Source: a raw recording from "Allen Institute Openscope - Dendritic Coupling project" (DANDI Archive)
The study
Awake, head-fixed mice, free to run on a wheel, watch a screen while a dual-beam two-photon mesoscope records two depths of a visual cortical area at once. Mice were habituated to Gabor-patch sequences and natural movies, whose patterns were violated in later sessions. The collection was made to ask whether coupling between apical dendrites and cell bodies depends on how well visual input matches predictions.

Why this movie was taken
It is one recording of many, not chosen for what it shows, and may be uneventful. Female mouse 662470 (Rbp4-Cre;Camk2a-tTA;Ai93, 98 days old), posteromedial visual area; GCaMP6f in layer 5 pyramidal neurons brightens as calcium rises with activity. Left: nominal depth 20 µm, aimed at apical dendrites. Right: 341 µm, aimed at cell bodies. A bright cell can ghost at the same spot in the other panel. Gabor sequences ('fixed' block; four 0.3 s images, then 0.3 s blank, every 1.5 s) run throughout; violating sequences at 7.9–13.6, 27.4–30.1 and 49.9–50.2 s. Mean running speed 0 cm/s throughout. Excerpt of 50.18 s, 160 frames, each averaging 3 raw frames (9.5 Hz), so about 0.31 s apart; motion-corrected and denoised; fixed contrast set separately per panel, gamma 0.7. Scale not recorded; view may be rotated or mirrored.

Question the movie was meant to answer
Does activity change in either plane, where and when, and does any change relate between planes or to regular and violating sequences?

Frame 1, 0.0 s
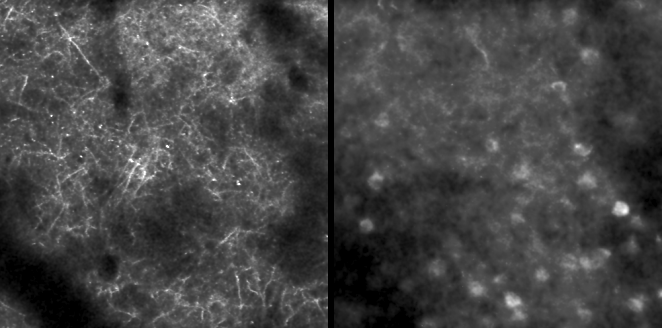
Layer 5 pyramidal neurons link deep cortex to its surface: each cell body sends an apical dendrite upward, and its tuft branches in layer 1. In other work, the tuft receives largely feedback and higher-order thalamic input, while the basal dendrites and soma get more local and feedforward drive. Back-propagating spikes and dendritic calcium spikes can couple the two compartments. This experiment asks whether that coupling changes when a learned Gabor sequence is violated.

Near the surface, GCaMP6f fills a dense mesh of thin, branching tuft dendrites with bright puncta, probably spines, varicosities or dendrites seen end-on. Broad dark bands there are probably pial vessels, which also shade the tissue below. In the deep plane, some two dozen somata stand out from hazy neuropil. Several are rings with dim centres, as expected when the indicator is kept out of the nucleus, which suggests healthy cells. A few brighter somata may be active or may simply hold more indicator; one frame cannot tell.

The mouse is stationary and regular sequences are running, so this is a reference state. Tufts and somata cannot be paired by position, because apical trunks may slant and the tufts of many cells intermingle.

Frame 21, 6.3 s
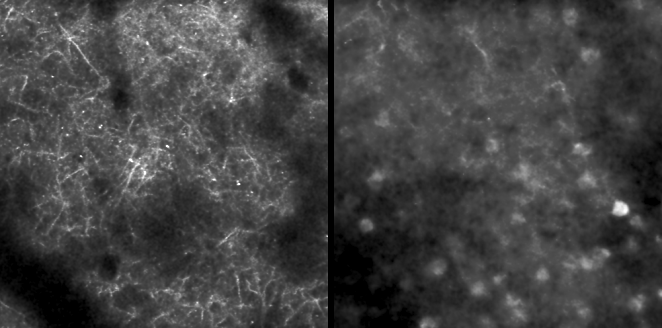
Layer 5 neurons are firing sparsely and independently during the regular sequences. One soma near the lower edge of the deep plane, bright at the start, fades by about 1.9 s, so it was probably finishing a calcium transient. Two deep points at the upper corner flash together at 3.5 s, a faint soma appears around 4.1 s, and a soma cut by the lower edge fires at 6.0 s. The brightest soma surges at 4.7 s, saturating the display, and is falling by 5.4 s, probably after a burst of spikes. That cell stays bright between events, so it may also hold more indicator or fire tonically.

The tuft is active too. A dendrite near the lower edge lights up at 0.3–0.9 s, scattered segments flash together at 1.3 s, one straight segment lights up at 1.9–2.2 s, and a long mid-field dendrite at 2.8 s. The 1.3 s group coincides with a faint rise in a lower-field soma at a different position; the others have no clear somatic partner. In primary visual cortex, tuft events without a somatic event were rare (PMC6974354), so cells outside the deep field are likelier than local dendritic events, though these remain possible. None of these events visibly repeats with each 1.5 s sequence.

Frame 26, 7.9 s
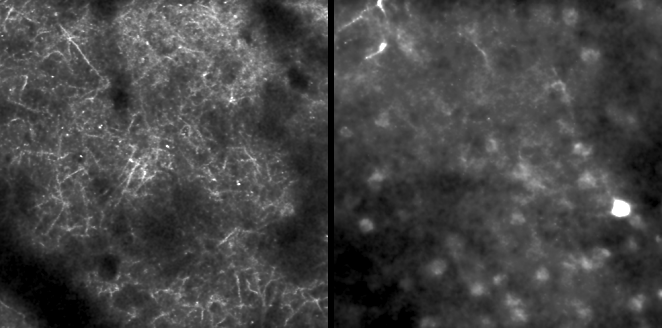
Layer 5 neurons now produce two strong calcium rises in the deep plane, while the tuft stays near baseline. A group of dendrites at its upper corner brightens faintly by 7.3 s and clearly at 7.6 s, across separate segments and a bulbous node. They probably belong to at least two neurons whose somata lie outside the plane. The straight process peaks at 7.6 s and is falling by 7.9 s, when the node is still rising, and it stayed at baseline when the node and one other segment flashed at 3.5 s. The node may be a trunk or branch point crossing the plane. Invading spikes are a simple explanation, but local dendritic spikes remain possible.

The brightest soma, declining slowly since 6.3 s, jumps at 7.9 s, probably with a new burst that adds to its ongoing activity. Its neighbours barely change, so this is not population-wide recruitment.

The violating block begins only at 7.9 s, so it cannot explain the dendritic onset. The somatic surge coincides with it, but this cell also surged during regular sequences. A faint patch at the matching spot in the tuft plane is probably that soma's ghost, not coupled tuft activity.

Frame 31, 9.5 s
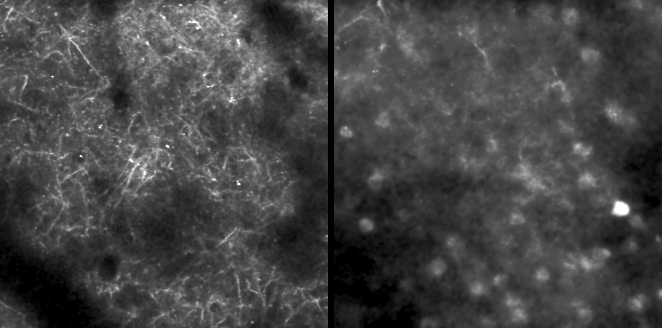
Layer 5 activity is passing from one small set of cells to another during the violating block, and the tuft now joins in. The dendrites at the upper corner of the deep plane fade from 8.2 s and approach baseline by 9.5 s, as calcium is cleared after their event. The brightest soma also declines, and its faint counterpart in the tuft plane fades with it, supporting the ghost reading.

Mid-field, a short deep process lights up from 8.2 s and peaks with a diffuse patch beside it at 8.8 s; the process is almost gone by 9.5 s, while the patch keeps about a third of its rise. This is probably a brief event in one cell lying partly out of plane. A lower-field soma peaks at 9.2 s, when a small soma at the far side also brightens.

In the tuft, a long dendrite lights up at 9.2 s, and a separate group of short segments follows at 9.5 s, in the same frame as a hazy soma in the deep plane. The long dendrite therefore precedes that soma's visible rise and may belong to another cell. The positions differ from the soma's, so this is not a ghost; one coincidence cannot show coupling or a response to violation.

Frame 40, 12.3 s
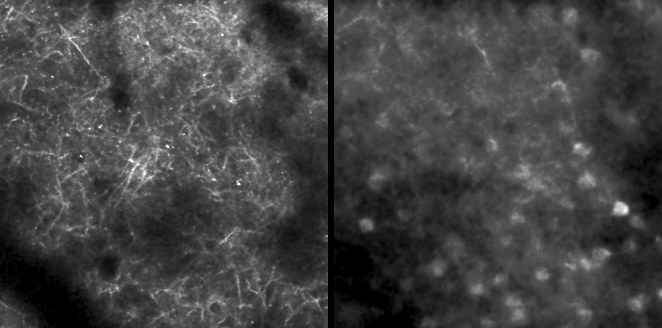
Layer 5 activity passes through a few more cells and then subsides while violating sequences are still running. The hazy soma that coincided with the tuft event fades over the next second or so and is nearly gone by 11.4 s, whereas those tuft segments have already dimmed by 10.1 s. Thin dendrites can clear calcium faster than a soma, but the two could equally belong to different neurons. The small far-side soma is also back to baseline by 10.7 s.

A soma near the lower edge of the deep plane is bright by 10.1 s, stays so at 10.4 s and decays by 11.4 s, probably after a short burst. Deep dendrites near the upper edge begin to rise at 10.4 s and peak at 10.7 s, when a tuft branch near the lower corner also flashes briefly; their positions do not match, so neither is the other's ghost, and shared origin is unproven.

By 12.3 s both planes are quiet, with the brightest soma still declining, which argues against a sustained, widespread response to violation.

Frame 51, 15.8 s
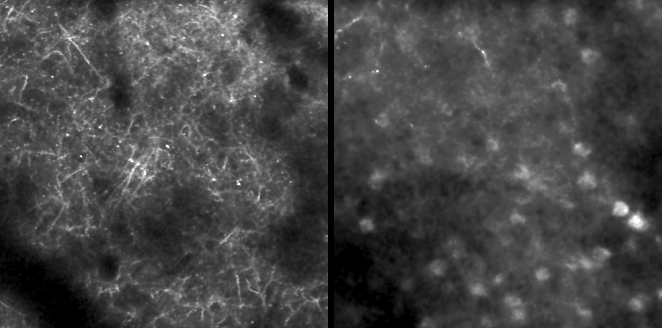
Layer 5 neurons keep firing one or a few at a time as regular sequences return after 13.6 s. The diffuse mid-field cell that was active at 8.8 s rises again from 12.6 s, with fine processes around it, and stays raised until about 14.2 s, so this event spans the end of the violating block. A soma in the lower field begins to brighten at 13.3 s, peaks at 13.6 s and flickers until about 14.5 s, probably after a few spikes. Neither can be assigned to one condition.

At 14.8 s a deep process at the upper corner lights up along its length, then dims from 15.5 s as bright beads stand out on a separate line nearby. These may be one neuron's dendrite and spines, or axonal boutons.

The strongest change comes last: a soma dim at 15.1 s rivals its neighbour, the brightest cell, by 15.8 s, probably after a burst of several spikes. That neighbour shows no matching surge, so adjacent cells fire independently. The tuft shows no clear accompanying event, and this large rise during regular sequences again weakens a violation-specific account.

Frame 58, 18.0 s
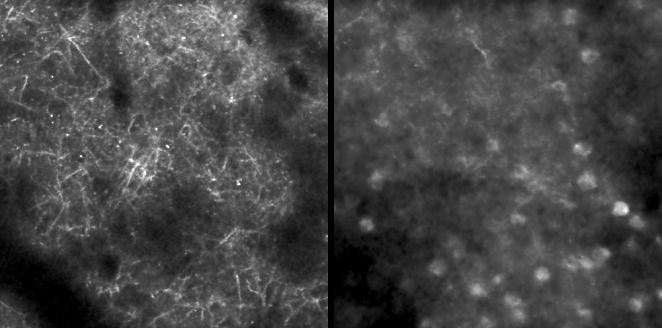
Layer 5 neurons clear calcium from the last burst while a few others fire briefly. The soma that surged at 15.8 s falls steeply by 16.4 s and keeps only a small residue by 17.0 s, a decay consistent with GCaMP6f after a short burst that was not sustained. Its bright neighbour stays high throughout, again separating the two cells.

At 17.0 s, nearly parallel tuft dendrites mid-field and separate branches toward the lower corner brighten together, then dim by 17.4 s. They may belong to one neuron or to several active together. In the deep plane two hazy cells near the upper edge have already risen at 16.7 s, and the soma cut by the lower edge jumps at 17.0 s, in the same frame as the tuft. None sits at a matching position, so ghosting is unlikely. The lower-edge soma also fired at 6.0 s, when these tuft dendrites stayed at baseline, which weakens a one-to-one link. However, about 40% of somatic events failed to reach the tuft in primary visual cortex (PMC6974354), so it does not exclude one. The coincidence occurs during regular sequences, so violation is not required.

By 18.0 s a lower-field soma begins brightening, probably with new spikes, while the tuft shows no comparable event.

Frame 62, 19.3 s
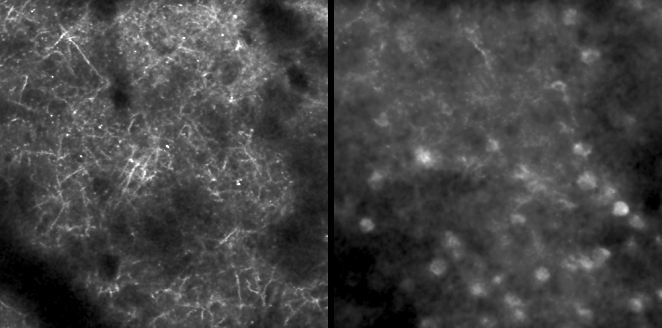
Layer 5 neurons begin another round of sparse firing, led by a cell that was almost invisible until now. This mid-field soma is faint at 18.6 s, jumps to among the brightest in the deep plane at 18.9 s and stays high at 19.3 s, probably after a burst of spikes. Its fuzzy outline suggests it lies partly out of focus, or that calcium also rises in its proximal dendrites. The lower-field soma that was rising at 18.0 s has already dimmed, so its event was brief.

In the tuft, branches crossing near the upper corner brighten at 18.9 s, in the same frame as the soma, and persist to 19.3 s. A second tuft dendrite, part of the one that lit up at 2.8 s when this soma was quiet, also brightens at 18.9 s. By 19.3 s other tuft segments have lit up, along with a lower-field soma and a hazy patch beside the brightest cell. The tuft branches and the leading soma are at different positions, so this is not a ghost. A shared neuron is possible, but this coincidence, during regular sequences, may also be chance or common input.

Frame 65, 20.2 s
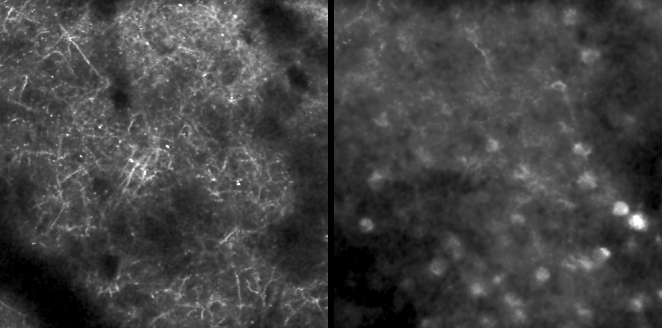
Layer 5 activity passes from the mid-field soma to the dim neighbour of the long-bright cell, again with almost no sharing between adjacent neurons. The mid-field soma loses about half its rise by 19.6 s and is nearly lost in the neuropil by 19.9 s, so its burst was brief and not sustained. The neighbour, probably the same cell that surged at 15.8 s, starts to rise at 19.9 s and is the brightest soma by 20.2 s. This steep climb suggests a burst that may still be adding spikes, while the long-bright cell beside it barely changes.

Two lower-field somata show smaller changes: one peaks at 19.6 s, and one end of a separate cluster rises by 20.2 s.

In the tuft, the crossing branches near the upper corner clear faster than the mid-field soma and are almost at baseline by 19.6 s. In other layer 5 recordings, dendritic transients also decay faster than somatic ones (PMC6974354), so this is compatible with one neuron but does not establish it. No comparable tuft event accompanies the new somatic surge, though that cell's tuft may lie outside the imaged plane. All this occurs during regular sequences.

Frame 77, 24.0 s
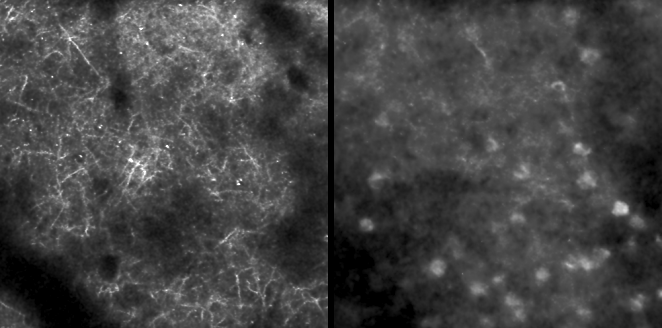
Layer 5 neurons return toward a quiet state after a few more isolated somatic events. The neighbour of the long-bright cell drops steeply by 20.8 s and is only slightly raised by about 22 s, so its surge was not sustained; the long-bright cell stays high, as before. The lower-field cell that rose at 20.2 s also fades by 21.5 s.

A lower-field soma on the far side of the deep plane is dim at 20.8 s, brightens sharply by 21.5 s, decays, then rises slightly again at 24.0 s. This fits a short burst followed by a few later spikes. One of the clustered lower-field somata also brightens modestly at 23.7 s. The tuft shows no clear partner for the main burst.

At 22.7 s the reverse occurs: tuft branches near the upper vessel and a branch point at the lower corner flash and fade, with no new somatic rise. A beaded tuft branch on the far side follows at 23.4 s, again without one. Spikes in cells outside the deep field, or less probably local dendritic events, could explain these. With only regular sequences running, neither plane needs a violation to be active.

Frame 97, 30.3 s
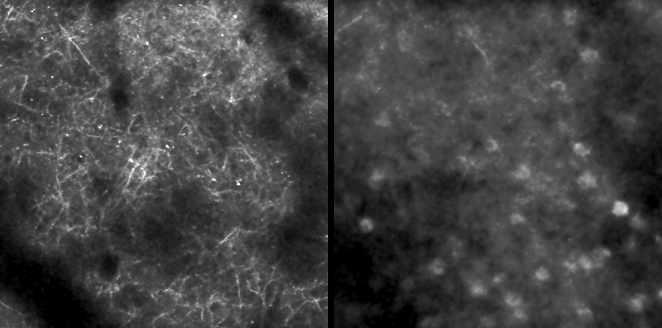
Layer 5 neurons are quiet until 26.8 s, then one soma and several tuft dendrites fire together in the second violating block. Upper-corner deep processes brighten at 26.8 s, before the violating sequences start at 27.4 s, and are back to baseline by about 28.7 s apart from a small rise at 30.0 s. Spikes invading a dendrite whose soma lies outside the plane would explain this, although a local dendritic spike or an axon remains possible.

The largest event begins at 28.1 s. One of the clustered lower-field somata surges to saturation at 28.4 s, probably with a burst of spikes, and loses most of its signal by 29.0 s. Several mid-field tuft segments and bright puncta rise in the same frame, peak with it at 28.4 s and fade by 29.0 s. A second set of tuft segments lights up at 28.7 s, after the soma has begun to fall, so it probably belongs to another cell.

The first set matches the soma in onset and peak, at different positions, so one neuron is plausible and ghosting unlikely. But the same soma rose modestly at 23.7 s without these segments, and a single strong match may still be chance or common input. It falls within a violating block, yet most other somata barely change, so it is not widespread recruitment.

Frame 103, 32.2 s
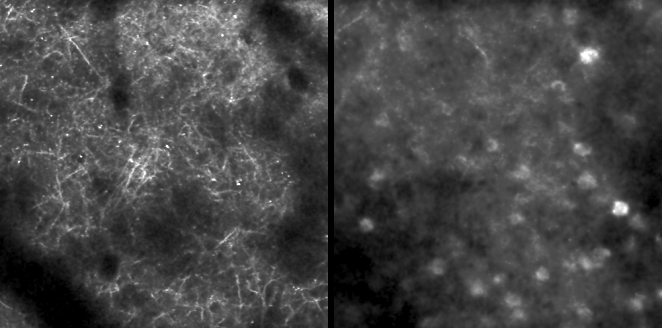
Layer 5 tuft and soma compartments now activate one after the other, rather than together, once regular sequences have resumed. In the tuft, a branching dendrite on the side opposite the long-bright soma begins to brighten by 31.2 s, lights up along its length and at a branch point at 31.6 s, and is near baseline by 31.9 s. No soma rises with it, so this is probably either a local dendritic event or spikes from a cell outside the deep field. Such quick clearance fits a brief event in a thin process.

In the deep plane, a soma near the upper edge stays dim through 31.9 s, then becomes one of the two brightest by 32.2 s, probably at the start of a spike burst. Its neighbours barely change. The tuft branch has already faded, and the gap of about 0.6 s is far longer than dendrite-to-soma signalling takes, so direct coupling is unlikely. Both onsets follow the end of the violating block at 30.1 s, although a delayed effect cannot be excluded.

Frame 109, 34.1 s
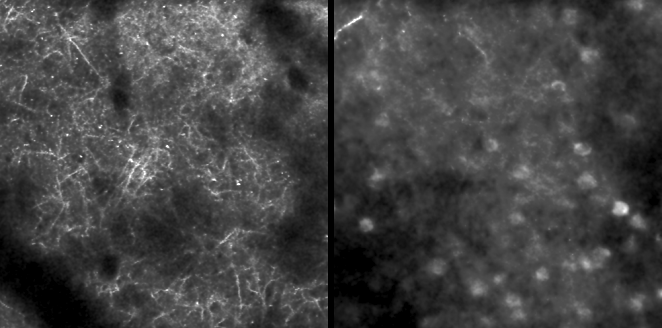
Layer 5 neurons continue to fire in turn, with each event confined to a single soma or process. The upper-edge soma that was bright at 32.2 s loses most of its signal by 32.8 s, so its burst was short. The neighbour of the long-bright cell begins to rise at 32.5 s, peaks at 32.8 s and falls steeply by 33.1 s, then decays slowly. This third isolated surge in that cell was briefer than the previous ones, probably driven by fewer spikes, while the long-bright cell shows no matching rise.

The straight deep process at the upper corner, faint through 33.5 s, brightens along its length at 33.8 s and further at 34.1 s. Its reactivation suggests renewed spikes in the same dendrite or axon. A hazy patch nearby rises with it and may be an out-of-focus part of the same neuron.

The tuft shows no clear partner for any of these events. All new onsets occur during regular sequences, so an ongoing violation is not needed.

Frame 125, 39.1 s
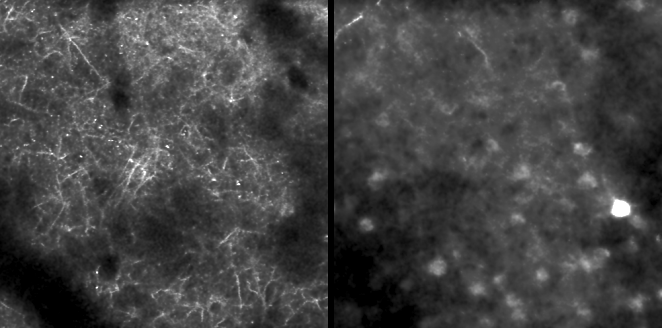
The long-bright layer 5 neuron bursts again, as it did at 4.7 and 7.9 s. It is nearly steady through 38.5 s but saturates the display at 38.8–39.1 s, so the soma's true peak is unknown. The faint, unsaturated patch at the matching spot in the tuft plane, probably its ghost, is so far weaker than at 8.2 s, so this need not be a larger burst. Thin processes beside the soma also become visible, probably proximal dendrites filling with calcium as spikes invade them, although glare may contribute. Its dim neighbour does not follow.

Earlier, a far-side soma and a mid-field tuft segment brighten together from 35.3 s and have dimmed by 36.6 s. A hazy deep cell then flares at 36.0 s and peaks at 36.3 s, together with a straight tuft dendrite near the lower edge. That dendrite also lit up at 2.2 s, when the hazy cell stayed at baseline, which weakens a simple pairing between them. Positions differ in both cases, so coupling, common input and chance all remain possible.

A soma cut by the upper edge fires at 34.4 and again at 36.9–37.2 s. The upper-corner deep process fades, then brightens again at 38.5 s, and a lower-field soma begins to rise at 39.1 s. All this occurs during regular sequences, so strong bursts need no concurrent violation.

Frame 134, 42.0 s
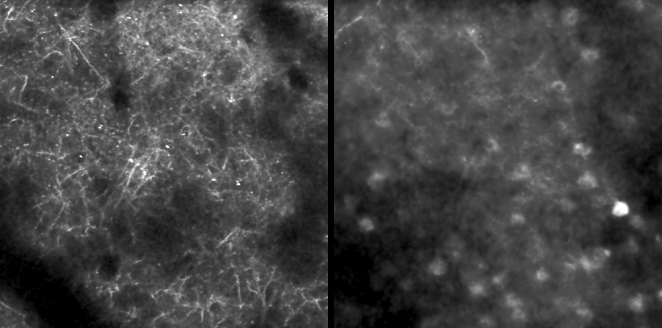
The long-bright layer 5 neuron sustains its burst for about a second, then slowly clears calcium. Its soma stays saturated, but the patch at the matching spot in the tuft plane is unsaturated: it dips at 39.4 s and reaches its own peak at 40.1 s. This suggests further spikes rather than one burst. By 42.0 s the soma has shrunk and shows internal shading, and both the patch and the processes beside the soma are faint. The shared time course strengthens the ghost reading, so the patch is not evidence of coupling. The dim neighbour still does not follow.

A lower-field soma that was only beginning to rise at 39.1 s surges to its peak at 39.4 s and then decays, while the upper-corner process is back to baseline by about 39.8 s, so those events end separately.

In the tuft, a bright spot beside the small lower vessel starts to rise at 39.4 s, in the same frame as that somatic surge, peaks with a nearby branch at 39.8 s and fades by 40.1 s. The positions differ, so this is not a ghost. The same soma burst at 21.5 s without lighting this spot, which weakens but does not exclude a link. Only regular sequences are running.

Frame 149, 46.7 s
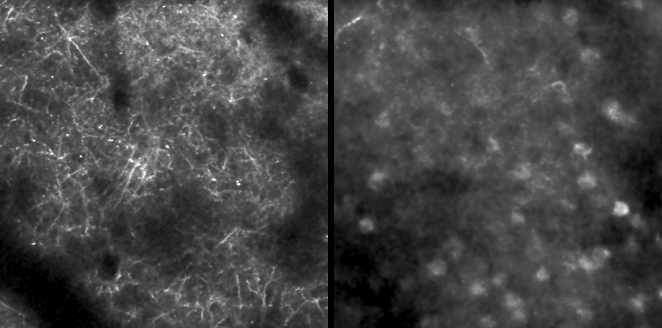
Several layer 5 cells fire in turn while the long-bright neuron clears calcium. At 42.3 s scattered lower-side tuft segments flash together, in the same frame as a lower-field soma. The same segments and the same soma rose together at 1.3 s, and neither shows another clear event so far. This repeated match, at different positions, makes it the best candidate yet for a soma and its own tuft, although two events cannot exclude common input or chance. The upper-corner deep process and hazy deep patches also rise at 42.3 s.

A straight tuft dendrite near the upper corner and a short segment across the small vessel brighten at 44.2 s, peak at 44.5 s and have largely faded by 45.1 s. A diffuse deep patch rises with them, and a soma cut by the edge peaks slightly later, at 44.8 s.

A far-side soma, faintly hazy at 44.2 and 45.1 s, surges at 46.7 s, probably after a burst; its blurred outline suggests it lies partly out of plane. Several tuft branches and puncta are already bright at 46.4 s, before it, so a burst from this soma is unlikely to have started them. It is the same cell that rose at 9.5 s, but the tuft segments active then stay at baseline now, which weakens that earlier pairing. The upper-corner process rises again at 46.7 s. Regular sequences run throughout.

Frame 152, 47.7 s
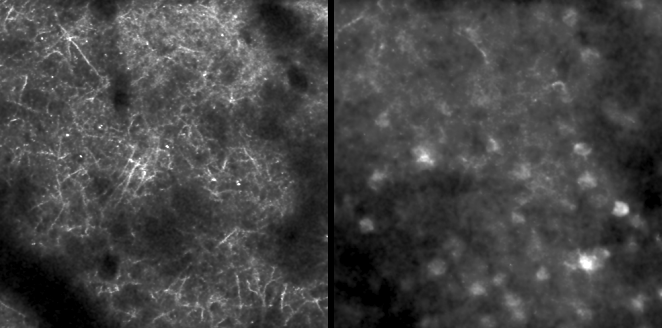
Layer 5 activity passes from the far-side soma to two other cells, again without recruiting their neighbours. The far-side soma peaks at 47.0 s, falls steeply by 47.3 s and is nearly lost by 47.7 s, so its burst ended quickly. The tuft branches and puncta near it in time are already dimming at 47.0 s, while the soma is still at its peak. They thus rose and fell ahead of it, which argues against the soma's burst as their trigger.

A mid-field soma, indistinct at 47.0 s, emerges at 47.3 s and brightens further by 47.7 s, probably as spikes accumulate. It is the cell that fired at 18.9 s, but the crossing tuft branches that lit up then stay at baseline now. An event of similar size without them weakens that pairing, although somatic events can fail to reach the tuft. In the lower-field cluster, one soma barely changes until 47.3 s, then saturates the display at 47.7 s, suggesting a strong burst. Its partner does not surge comparably, and the long-bright soma stays nearly steady.

A short tuft segment near the lower edge brightens at 47.3–47.7 s, but no widespread tuft event follows. All this precedes the violation at 49.9 s, so these bursts arise during regular sequences.

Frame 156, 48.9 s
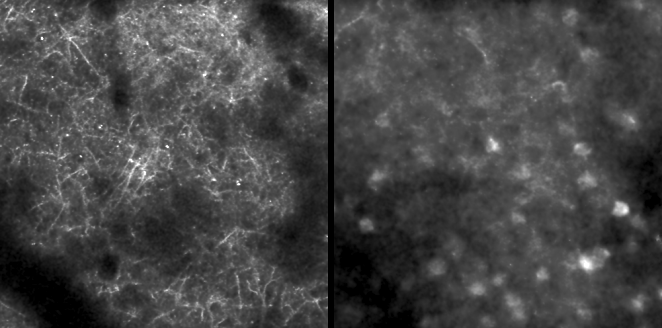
The lower-field layer 5 neuron adds to its burst, then begins clearing calcium. Its saturated area grows from 47.7 to 48.0 s, probably because further spikes arrive before the first calcium is removed, then shrinks through 48.9 s. Fine processes next to the soma are clearest early and dim with it, as expected if spikes invade proximal dendrites, although glare may contribute. Its partner does not surge. The mid-field soma that emerged at 47.3 s has already lost most of its signal by 48.0 s, so its burst ended sooner.

At 48.9 s, two other deep cells rise in the same frame: a second mid-field soma, and a hazy one in the dark, probably vessel-shaded tissue at the edge. They are far apart, so common input or chance are both possible.

In the tuft, a lower-side segment brightens at 48.3 s and a few puncta near the upper vessel at 48.6 s; both are fading by 48.9 s. Neither has a new somatic onset in its frame, so these are probably local events or cells outside the deep field. All of this precedes the violation at 49.9 s.

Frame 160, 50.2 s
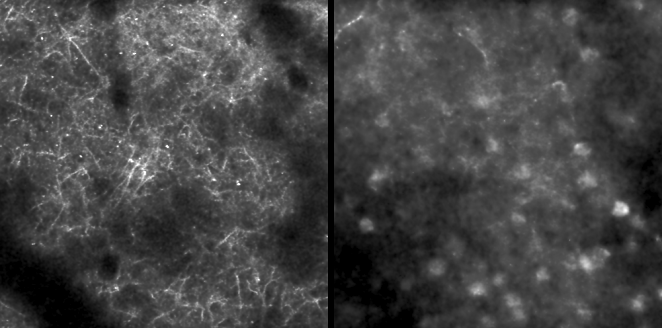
Layer 5 neurons finish their latest bursts as the violation begins, and neither plane shows a widespread response. The second mid-field soma stays bright at 49.2 s, drops by 49.5 s and is near its dim level by 50.2 s. The hazy edge cell is already fading by 49.2 s, so their near-shared onset was brief. The burst soma of the lower-field pair keeps clearing calcium, while the long-bright soma barely changes.

The upper-corner deep process brightens again along its beaded length from 49.2 s, stays high to 49.9 s and is fading by 50.2 s, probably reflecting renewed spikes in the same dendrite or axon. Its onset precedes the violation at 49.9 s.

At 50.2 s a diffuse deep patch rises above the mid-field soma, faintly visible at 49.9 s. It is the hazy cell that flared at 36.3 s, but the straight tuft dendrite active then stays at baseline, so those two again part company. A small tuft spot brightens near the lower edge at a different position. The recording ends too soon to link either to violation. Overall, both planes show sparse, brief activity in both conditions. Most cross-plane coincidences do not recur; the tuft group and lower-field soma active together at 1.3 and 42.3 s are the exception, and coupling remains unproven.

